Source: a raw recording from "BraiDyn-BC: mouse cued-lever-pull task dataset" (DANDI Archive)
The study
25 water-restricted, head-fixed mice were trained over 15 sessions to pull a lever with the right forelimb within 1 s of a tone and hold it for water, while the dorsal cortex was imaged.

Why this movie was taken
It is one of many recordings collected to relate cortex-wide activity to movement and learning; this minute was not chosen for its content. Awake female VG1-GC#109 (VGluT1-Cre::Ai162, 132 days old), training day 12. GCaMP6s in excitatory neurons reports population calcium, not single cells, through intact skull. Olfactory bulbs top, visual cortex bottom, left hemisphere left. Left panel: blue-excited fluorescence, fixed contrast. Right panel: blue minus violet dF/F (reduces blood-flow signals; some remain on vessels), relative to each pixel's 25th percentile in the clip, -9.9% (black) to +34.7% (white). 199 frames, 0-59.4 s, each averaging 9 raw frames (about 0.3 s), blurring faster events. No spatial scale. Tones (0.2 s): 3.9, 14.7, 49.1 s (successful pull; water 4.1, 14.8, 49.3 s); 32.2, 55.3 s (pull too short); 9.7, 25.7, 39.8, 44.5 s (missed). Other pulls include 16.1-18.5, 21.3-22.0, 28.2, 35.4-35.9 s. Load-sensor movement is also recorded.

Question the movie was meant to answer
How, if at all, does activity across the dorsal cortex vary with tones, pulls, water and body movement?

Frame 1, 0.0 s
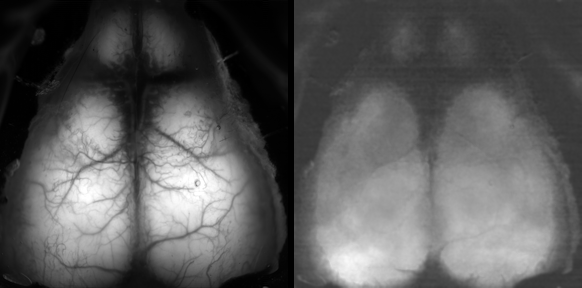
The dorsal cortex of this awake mouse is a connected sheet: frontal and motor areas lie behind the olfactory bulbs, somatosensory areas farther back and to the sides, retrosplenial cortex along the midline, and visual cortex at the rear. Its VGluT1-lineage excitatory neurons carry GCaMP6s, which brightens when spiking and synaptic input raise calcium. Each patch pools many cell bodies, dendrites and axons, and the indicator's slow decay outlasts the spikes themselves. In other work, thalamic input, long-range and callosal connections, and arousal-linked neuromodulation coordinate these areas, and movement often engages much of the cortex. The task asks a thirsty mouse to turn a tone into a right-forelimb pull, for which left motor cortex is the main expected controller, so the test is whether tone, pull, water and body movement recruit distinguishable patterns.

Now, almost four seconds before the first tone, the cortex is already active. Most of both hemispheres sits modestly above its low reference level, and posterior cortex, especially left visual cortex, has the highest calcium, while frontal cortex is lower. This is therefore ongoing activity rather than a response to a listed cue. Visual input, arousal or an earlier movement could contribute, but one frame cannot separate them.

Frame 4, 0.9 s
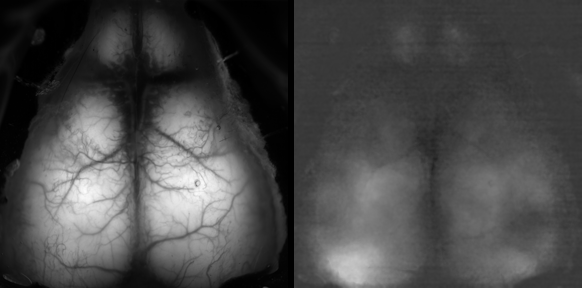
The cortex is coming down from the shared active state in which the clip began, with front, flanks and midline leaving before the rest. By 0.6 s medial frontal and motor cortex, lateral somatosensory cortex, probably including barrel fields, and the retrosplenial midline have all lost well over half of their raised calcium, while matching islands of more medial somatosensory-parietal cortex still stand out in both hemispheres. By 0.9 s the islands are dimming too, and lateral somatosensory cortex has begun a small rebound. GCaMP6s clears slowly, so a fall this fast suggests that excitatory firing dropped sharply across these areas. The near mirror symmetry fits shared callosal, thalamic or neuromodulatory drive rather than control of one forelimb. The load sensor averages only 0.2 of its session mean over these two seconds, so a large body movement is an unlikely cause and an arousal change remains possible.

Left visual cortex stays at its maximum until 0.6 s and then also begins to fall, with only a weaker counterpart on the right. It is therefore at least partly independent of the global decline, possibly through its own visual input. No listed tone or pull falls here, so this is spontaneous variation that any later task response must be judged against.

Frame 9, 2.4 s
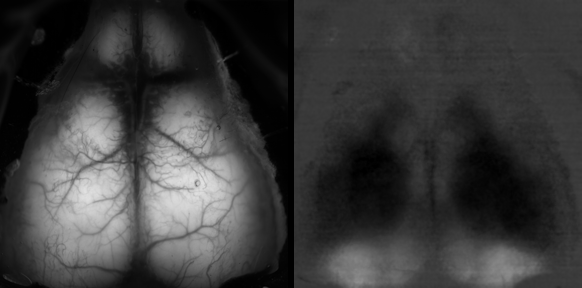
Somatosensory cortex now falls silent in both hemispheres while visual cortex stays active, so the earlier decline has become a split between networks. The brief rebound of lateral somatosensory cortex peaks at 1.2 s. From 1.5 s calcium then drops below its low reference level, first beside medial frontal cortex in probable limb sensorimotor areas, then backward and sideways across somatosensory-parietal cortex, and it is deepest at 2.4 s. Paired medial frontal patches and a retrosplenial strip hold out to about 2.1 s before fading, which suggests that this midline network is driven separately.

The symmetry again favours shared drive. The load sensor is low both before and during the trough (0.2, then 0.3 of the session mean), so the silence does not mark a recorded switch from moving to still; withdrawn thalamic or arousal input could explain it as well. Raw fluorescence over the islands falls almost as far as the corrected signal, so delayed blood flow adds little here. Right visual cortex has caught up with the left by 1.8 s, which weakens my earlier suggestion of a lasting left-sided visual input. The first tone, still 1.5 s away, will therefore reach a cortex already low in somatosensory activity unless this state changes.

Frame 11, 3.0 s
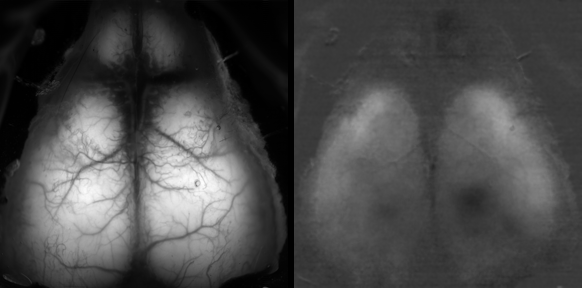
The cortex now swings out of its silent state, starting from the front and side. By 2.7 s, matching bands of anterolateral frontal cortex, probably including orofacial motor areas, have become active while somatosensory-parietal cortex is still in its trough. By 3.0 s activity has extended backward along lateral somatosensory cortex, probably mouth and whisker areas, and more weakly into medial motor cortex. A small parietal patch recovers last, especially on the right, and the midline stays low. Visual cortex does the opposite, fading at 2.7 s and losing its prominence by 3.0 s.

A rise this fast fits renewed excitatory firing better than slow blood flow. Its cause is not recorded: the lick sensor registers no contact and the load sensor stays at 0.3 of its session mean, so licking onto the spout or a large body shift is unlikely, whereas whisking, a small jaw movement or an arousal input could go unregistered. Faint relief at fixed debris reflects a tiny shift of the whole image, which does not say what moved. The tone is still 0.9 s away, so this is spontaneous, and the low somatosensory state I expected it to meet has already lifted.

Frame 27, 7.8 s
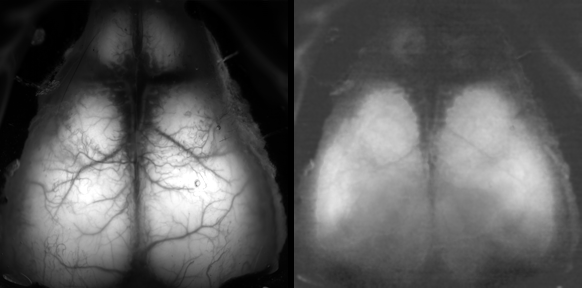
The first rewarded trial is followed by a sequence of cortical states rather than one motor burst. At the tone (3.9 s), anterolateral frontal cortex is active, but left medial somatosensory cortex and visual cortex are low. My claim that the somatosensory trough had lifted therefore held only briefly. In the next sample (4.2 s), spanning water delivery, activity rises over the whole sheet, most sharply in the somatosensory-parietal islands and visual cortex. By 4.5 s the islands stand out while frontal cortex falls, and the olfactory bulbs climb until about 5.1 s, perhaps reflecting sniffing. At 5.4 s the islands stand alone beside low medial motor and lateral somatosensory cortex.

By 6.3 s the pattern has inverted, with medial motor patches and lateral, probably whisker or mouth, cortex active while posterior cortex is dark. By 7.8 s activity has spread strongly across frontal and somatosensory cortex, leaving visual cortex lowest. This late surge has no listed event, no lick contact is registered after the water, and the load sensor reads only 0.1 of its session mean, so neither contact licking nor gross body movement explains it; whisking or an internal arousal change could. Its bilateral symmetry argues against a right-forelimb command alone, and 0.3 s averaging mixes pull and water.

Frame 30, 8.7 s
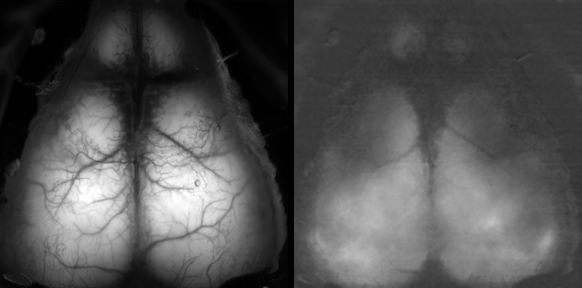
The surge leaves frontal and lateral sensorimotor cortex and moves to the back of the brain in less than a second. By 8.1 s parietal and retrosplenial cortex are filling in while frontal and lateral somatosensory cortex are still high. By 8.4 s the anterolateral areas have dropped and visual cortex has risen. At 8.7 s the earlier map is reversed, with posterior cortex high and anterolateral cortex near background. Because posterior firing builds before the front has emptied, this is a handover between networks rather than a global shutdown.

Medial motor cortex fades last, more slowly on the left, again grouping with the retrosplenial midline. Small hotspots at the right parietal-visual border and far lateral edge, with a broader left posterior patch, may be higher visual areas, so local input adds to the bilateral drive. Raw fluorescence over the front falls even further than the corrected signal, so the frontal drop is not made by the correction. No movement is recorded that could have ended here: the load sensor stays low (0.1, then 0.3 of its session mean) and no lick is registered, leaving whisking or an arousal transition as possible causes. No cue or pull is listed; the next tone, at 9.7 s, is still a second away.

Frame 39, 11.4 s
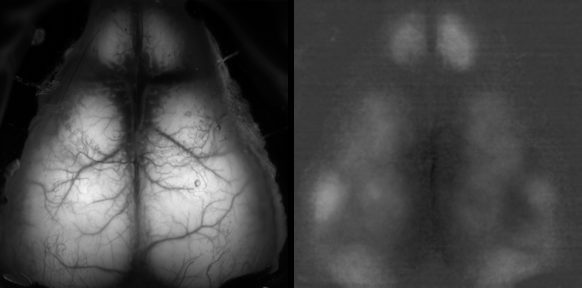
The missed tone (9.7 s) is followed by widespread cortical activity without a pull, so forelimb action is not required for this pattern. Anterolateral cortex first finishes its fall at 9.0 s, leaving medial motor and posterior cortex active, but activity is already broad again by 9.6 s. With 0.3 s averaging, the tone cannot be credited with starting that recovery.

By 10.2 s both hemispheres are high, most strongly at a left far-lateral focus, which could be auditory or lateral whisker/secondary somatosensory cortex, and in left visual cortex. As the background falls, paired medial somatosensory islands, probably hindlimb or trunk, stand out at 10.5-10.8 s, as after the rewarded tone. The olfactory bulbs had been flat through the recovery and climb only after the tone, from about 2% to 11% by 10.8 s, perhaps from sniffing. The load sensor rises only slightly, to 0.4 of its session mean, so cue-evoked arousal with at most a small movement fits better than a large body movement. In other work, sounds evoke small whisker and body twitches that can account for the activity they evoke in visual cortex [PMC9905016].

By 11.4 s retrosplenial and medial frontal cortex are lowest, while lateral foci persist. The midline network therefore does not always fade last, although it still behaves as a group.

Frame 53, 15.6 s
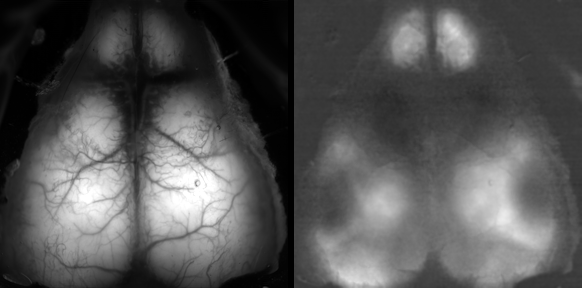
The second rewarded trial reverses the cortical map, much as the first did, but the reversal begins before the cue and comes with the strongest body movement of the minute. After falling almost everywhere by 12.0 s, frontal and lateral cortex restart abruptly at 12.3 s, lapse by 13.2 s and rise again, while paired somatosensory-parietal areas stay in a trough; activity is broad by 14.1 s. At 14.4 s, just before the tone (14.7 s), the islands are already climbing and the front is beginning to fall, so the tone and pull cannot have started this switch, though they may have strengthened it.

By 15.0 s, after pull and water, frontal and motor cortex are near reference, while the islands, posterior visual areas and the olfactory bulbs are high. The bulbs and right posterolateral cortex strengthen by 15.6 s, when a lick contact is registered. Raw fluorescence also rises over the islands, supporting real calcium. The dark lateral patches are probably barrel cortex.

The islands reach about the level seen after the missed tone and stand out more mainly because the front is quiet. The load sensor averages 2.2 times its session mean over 14-16 s, so limb, trunk and postural feedback probably drives much of the pattern. No left motor excess appears, although averaging could hide a brief pull command.

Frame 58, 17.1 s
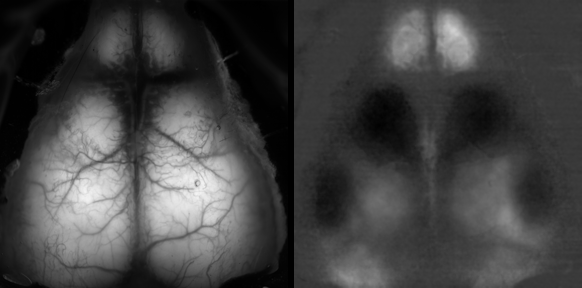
Right parietal and medial somatosensory cortex now fires a strong lateralised burst, then frontal-motor cortex falls quiet between lever pulls. At 15.9-16.2 s a crescent wrapping around the quiet probable barrel field surges, overlapping a brief unrewarded pull at 16.1 s, and raw fluorescence rises with it. The left side joins less strongly: its island climbs from about 21% to 30%, but its crescent reaches only about half the right-hand level, and right medial motor cortex also exceeds left. This breaks the usual symmetry on the side opposite the one expected for a right-forelimb command. The mouse is moving strongly here, with load 2.2 times the session mean over 14-16 s and still 1.0 over 16-18 s, so it has probably moved or loaded its left limbs or trunk, but averaging cannot firmly order burst and pull onset.

The crescent fades from 16.5 s, lingering longest at its rear. By 17.1 s paired frontal-motor areas and both probable barrel fields are below reference, while the islands stay modestly raised. Raw fluorescence falls there too, but by less, so part of the depth comes from the blood-flow correction. No pull is registered at this moment, and the load reading argues against stillness as the cause. The persistent midline streak may be vascular, since it follows the sinus. The olfactory bulbs stay high, perhaps through odour- or breathing-related drive.

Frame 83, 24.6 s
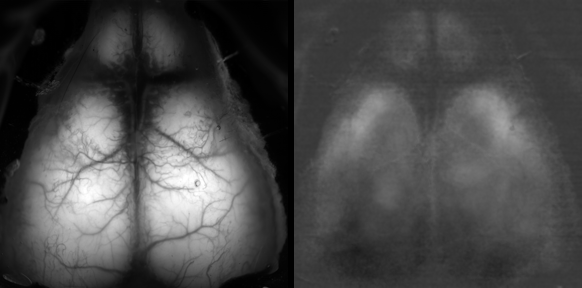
The cortex runs through a similar cycle around uncued, unrewarded pulls, so neither tone nor water is needed for it. Between two short pulls (18.3 s), the somatosensory-parietal islands have become nearly symmetric while frontal-motor and probable barrel cortex stay low; raw fluorescence there is back near its reference, so this depth owes much to the blood-flow correction. By 19.5 s the islands have collapsed into a broad somatosensory trough. The midline recovers first: at 20.1-20.4 s medial frontal and retrosplenial cortex light up as one band through the trough, then sink by 20.7 s. Anterolateral frontal cortex restarts only at 21.0 s. The islands rise by 21.6 s, during a run of brief pulls (21.3-22.0 s), and with posterior visual areas and olfactory bulbs are still high at 22.2 s.

This favours limb feedback, posture or the movement itself over reward. The bulbs rise with the islands but fall more slowly, which weakens my suggestion of separate drive; sniffing may accompany the pulls.

A second trough follows by 23.4 s, deepest laterally rather than over the islands, so it is not simply their delayed blood-flow echo, though blood flow may contribute. By 24.6 s bilateral anterolateral cortex, probably orofacial, leads recovery while visual cortex stays low, 1.1 s before the next tone.

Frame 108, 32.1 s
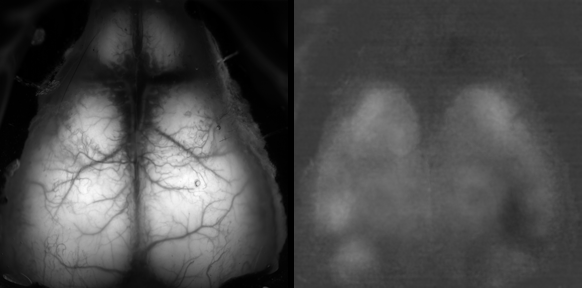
The somatosensory-parietal islands now surge before the listed pull at 28.2 s, so feedback from that pull cannot have started them. Around the missed tone (25.7 s), these areas are in paired troughs while anterolateral frontal cortex, the medial frontal-retrosplenial band and posterolateral foci are active. The islands begin rising within about half a second of the tone, and by 27.0 s the map has reversed: the islands, especially the right, and posterior cortex are high, the olfactory bulbs are modestly raised, and anterolateral frontal cortex is low. The first missed tone was also followed by islands and bulbs, so tone-triggered arousal with a small movement becomes more plausible, though postural preparation could contribute; the load sensor rises from 0.2 to 0.6 of its session mean.

At the pull itself the islands stand nearly alone, with no left motor excess. By 29.7 s posterior cortex has fallen into a trough, while medial motor and far-lateral foci are active. Frontal-motor and lateral cortex strengthen by 30.9 s. By 32.1 s, just before the next tone, activity is more even, with left lateral and visual foci and a low right posterolateral patch.

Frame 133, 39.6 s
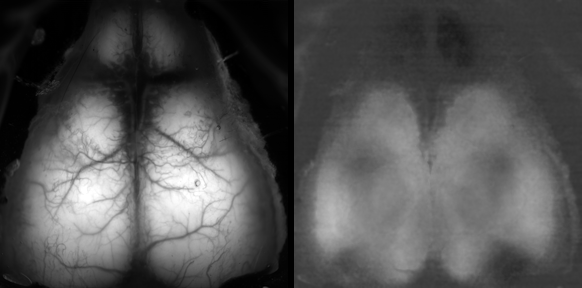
The cortex passes through two cycles, and both the cued short pull and the uncued pulls are followed by an island rise, but with different surroundings. After the tone (32.2 s) and its too-short pull (32.3 s), the somatosensory-parietal islands and posterior visual areas brighten at 32.7 s, with a faint rise in the olfactory bulbs, and fade within about half a second. Paired anterolateral, probably orofacial, bands then dominate until 33.6 s. By 34.5 s activity has moved to medial motor and far-lateral cortex around a somatosensory trough.

Medial motor, far-lateral and retrosplenial cortex are already strong at the next pull (35.4 s). Just after a second pull (36.0 s), the islands and lateral cortex are high, with raw fluorescence up too, but frontal-motor cortex also stays active and only the right olfactory bulb rises, weakly. The islands and bulbs are therefore not tightly coupled, and pulling does not require frontal suppression. The pattern probably depends on accompanying facial and postural movement.

By 37.2 s posterior cortex has collapsed, perhaps with delayed blood flow. At 38.4 s retrosplenial cortex joins medial motor cortex in a band too broad to be the sinus alone, so midline signal is not merely vascular. Somatosensory cortex largely refills by 39.6 s, but lateral visual areas stay low just before the next tone.

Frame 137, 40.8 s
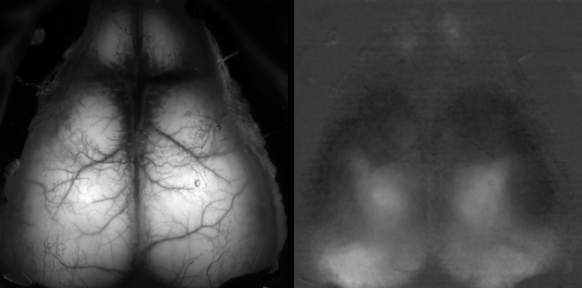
The missed tone (39.8 s) is followed by the same front-to-back handover seen around earlier tones and pulls, again without a forelimb pull. At 39.9 s frontal and lateral sensorimotor cortex is still strengthening, especially on the right, while lateral visual areas stay low. By 40.2 s visual cortex has filled in on both sides and the front is fading. By 40.8 s frontal-motor and lateral, probably barrel, cortex lie below reference, leaving the somatosensory-parietal islands and visual cortex high, the left visual focus strongest.

The islands rise only modestly and stand out mainly because their surroundings collapse, whereas visual cortex truly reverses. Raw fluorescence over the front falls further than the corrected signal, so this is a sharp drop in firing rather than a product of the correction. The load sensor stays low (0.2-0.3 of its session mean), so neither a body movement nor its end is recorded, although a whisker or facial change could be too small to register. The olfactory bulbs brighten weakly. Recurrence after several tones makes a cue-triggered orienting or arousal response more plausible, but uncued cycles look similar, so the tone's role remains unproven.

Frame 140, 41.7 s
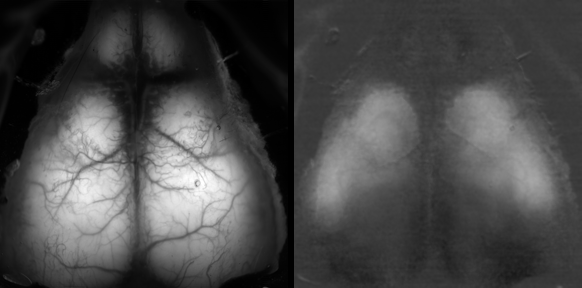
The cortex swings back to a front-and-side active state, about two seconds after the missed tone and with no listed pull, so the forelimb response is not needed to drive it. The somatosensory-parietal islands and visual cortex fade first, by 41.1 s, while probable barrel cortex sinks to its lowest point, especially on the right. Matching anterolateral frontal bands switch on at 41.4 s. By 41.7 s activity has spread medially into motor cortex and backward through lateral somatosensory cortex, while the retrosplenial midline and posterior cortex stay low.

Unlike the overlapping handover at 8.1 s, the rear here empties before the front restarts. Probable barrel cortex goes from deep trough to strong activity within 0.6 s, too fast for blood flow alone and consistent with renewed excitatory firing. No lick contact is registered and the load sensor stays at 0.3 of its session mean, so contact licking or gross movement is not supported. Whisking could supply motor drive and facial feedback without registering, but a shared arousal input could equally recruit both hemispheres so evenly.

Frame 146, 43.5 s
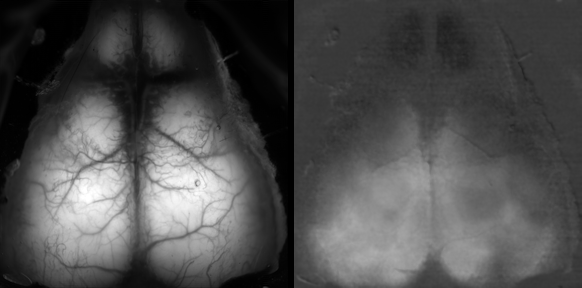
The cortex hands activity from front to back again, this time in two pulses and with no listed tone or pull. Anterolateral frontal and lateral somatosensory cortex peak at 42.0 s while visual cortex sinks into a deep trough. As the front fades, left medial somatosensory cortex begins filling at 42.3 s, and by 42.6 s retrosplenial and medial parietal cortex have joined. Frontal and lateral areas rise again at 42.9 s, before activity becomes broad at 43.2 s. By 43.5 s anterolateral cortex has emptied, while parietal and visual cortex stay high and medial motor cortex lingers.

A small left somatosensory focus at 42.6 s, with raw fluorescence up too, faces a low right patch that persists. This asymmetry suggests right-sided limb or trunk input on top of the shared drive, perhaps from an unlisted movement. The olfactory bulbs stay low while posterior cortex is high, further separating the two. The next tone is a second away, so the cortex can make this handover without a fresh cue.

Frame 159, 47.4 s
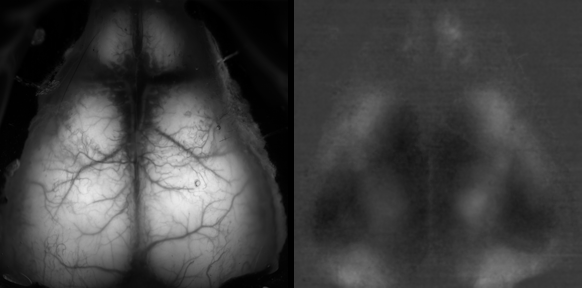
The missed tone (44.5 s) is followed by sustained activity in somatosensory-parietal and visual cortex, with no listed pull. The handover at 43.5 s was brief: frontal and lateral cortex had refilled by 44.1 s, before the cue, and the whole sheet was already dimming at 44.7 s, leaving retrosplenial bands slightly prominent. At 45.0 s, within half a second of the tone, visual cortex jumps and the islands brighten; by 45.6 s the right island, posterior visual areas and olfactory bulbs stand out, while medial motor cortex is low.

The islands persist through 46.8 s, and the left one even strengthens, so continuing input rather than slow GCaMP6s decay probably maintains them, perhaps from posture or limb loading. Frontal-motor and probable barrel cortex meanwhile sink into a deep trough, and raw fluorescence falls just as far over frontal-motor cortex, so this loss of calcium is not made by the blood-flow correction. A similar map appeared around 17 s with much stronger body movement, so it does not require pulling or vigorous movement. The load sensor edges up from 0.2 to 0.4-0.6 of its session mean, which does not suggest the animal simply froze.

By 47.4 s anterolateral, probably orofacial, bands have reactivated within 0.6 s as islands and visual cortex fade, 1.7 s before the next tone.

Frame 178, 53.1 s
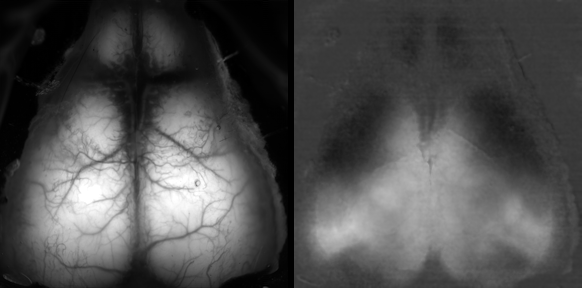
The third rewarded trial shows only a brief, weak version of the earlier island map, and frontal and lateral networks then take over. Broad posterior activity at 48.3 s had dimmed, and the anterolateral bands had restarted by 48.9 s, before the tone (49.1 s), so that front activity was not cued. At 49.5-49.8 s, just after pull and water, the somatosensory-parietal islands, posterior visual areas and olfactory bulbs rise together while medial motor cortex stays low. By 50.1 s this has gone, and by 50.4 s frontal-motor and paired far-lateral, probably whisker or mouth, foci are strong while the islands lie in a trough. Sustained island activity is therefore not a fixed consequence of reward. The load sensor reads 0.7 of its session mean at the pull and 0.2 afterward, and no lick contact is registered, so drinking is not documented as the cause of the later map.

By 51.3 s medial motor and retrosplenial cortex have joined. Left motor cortex is stronger, but two seconds too late to be this pull's command. After dimming at 52.2 s, retrosplenial, parietal and posterolateral cortex surge by 53.1 s, with raw fluorescence up, while anterolateral cortex collapses. The olfactory bulbs stay low, and the next tone is 2.2 s away, so this is again an uncued handover.

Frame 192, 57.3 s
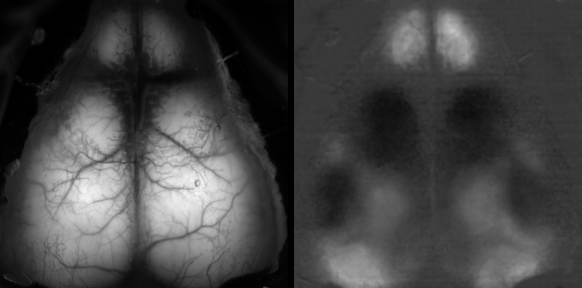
The too-short pull brings back the map seen after the first two rewards, so water is not needed for it. The uncued handover ends first: frontal-motor cortex partly refills by 53.7 s while retrosplenial and parietal cortex stay high. The whole sheet then dims, leaving a left visual focus at 54.6 s and an almost even, low state around the tone (55.3 s).

From this quieter start, the olfactory bulbs begin rising at 55.5 s and the somatosensory-parietal islands by 55.8 s; the islands peak near 56.4 s, during a second pull (55.9-56.3 s), as frontal-motor cortex falls below reference. This timing strengthens the case for a task-linked response. The load sensor jumps to 1.5 times its session mean over 56-58 s, so tone, pull and body movement remain inseparable. The islands are nearly symmetric and left motor cortex shows no excess, favouring bilateral limb or trunk input, probably bracing, over the forelimb command. A thin midline streak at 55.5 s follows the sinus and is probably vascular.

By 57.3 s the islands fade while the bulbs persist and posterior visual areas strengthen, so these signals can separate; sniffing may sustain the bulbs. Probable barrel cortex deepens during this movement rather than in stillness, partly through the blood-flow correction, since raw fluorescence there falls less.

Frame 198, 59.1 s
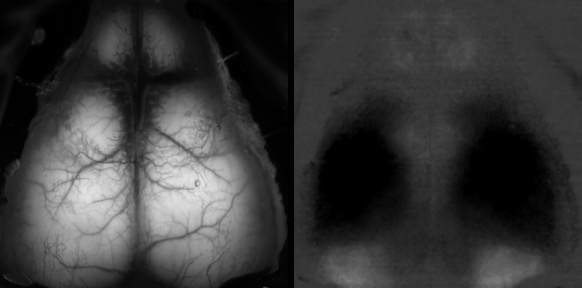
Somatosensory cortex falls into the deepest trough of the clip, about three seconds after the too-short pull, while visual cortex stays active. The islands fade first, by 57.6 s, leaving right parietal and posterolateral cortex briefly high. From 57.9 s the left probable barrel and limb areas sink, the right follows by 58.5 s, and the paired troughs keep widening through 59.1 s. The olfactory bulbs are nearly back to background by 58.5 s, so they outlast the islands only briefly, whereas visual cortex declines but remains above reference on both sides.

Only the most medial frontal strip returns to background; the rest of frontal-motor cortex stays low, and the midline is spared, so this is not a global shutdown. The split resembles 2.4 s, before any tone. Here the load sensor falls from 1.5 to 0.2 of its session mean, so reduced touch and limb feedback after movement is a fair explanation. Raw fluorescence falls clearly over the islands but little over probable barrel and motor cortex, so much of the lateral depth comes from the blood-flow correction and may be overstated. Anterolateral cortex has not restarted by 59.1 s. Overall, the cortex repeatedly moves through bilateral states that tones and movements may trigger or reset, but no single event uniquely determines them.

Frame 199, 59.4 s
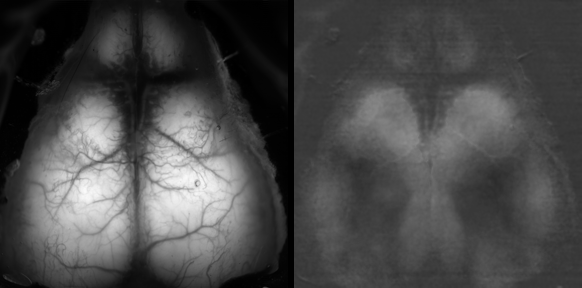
The cortex snaps out of its deep trough within one 0.3 s sample. Frontal-motor cortex lights up on both sides, from the anterolateral, probably orofacial, areas inward to medial motor cortex. Retrosplenial cortex joins as a widening midline fan, along with far-lateral, probably whisker or mouth, foci that are slightly stronger on the right. The somatosensory-parietal areas rise only to near background and remain the lowest regions, and visual cortex loses its prominence.

A recovery this fast fits renewed excitatory firing, and raw fluorescence leaps with it, by about 14% over probable barrel cortex, so the restart is real. It does not undo the caution about the trough: the raw signal had barely dropped there, so part of the earlier depth came from the blood-flow correction. The cause of the restart is not recorded. No lick contact is registered and the load sensor averages 0.2 of its session mean, which leaves whisking, a small facial movement or an arousal input as possibilities. The last tone was at 55.3 s and the last pull ended at 56.3 s, so this is uncued. Unlike the restarts at 3.0 and 41.7 s, the retrosplenial midline is recruited together with the front, so even this recurring switch varies in which networks it includes.

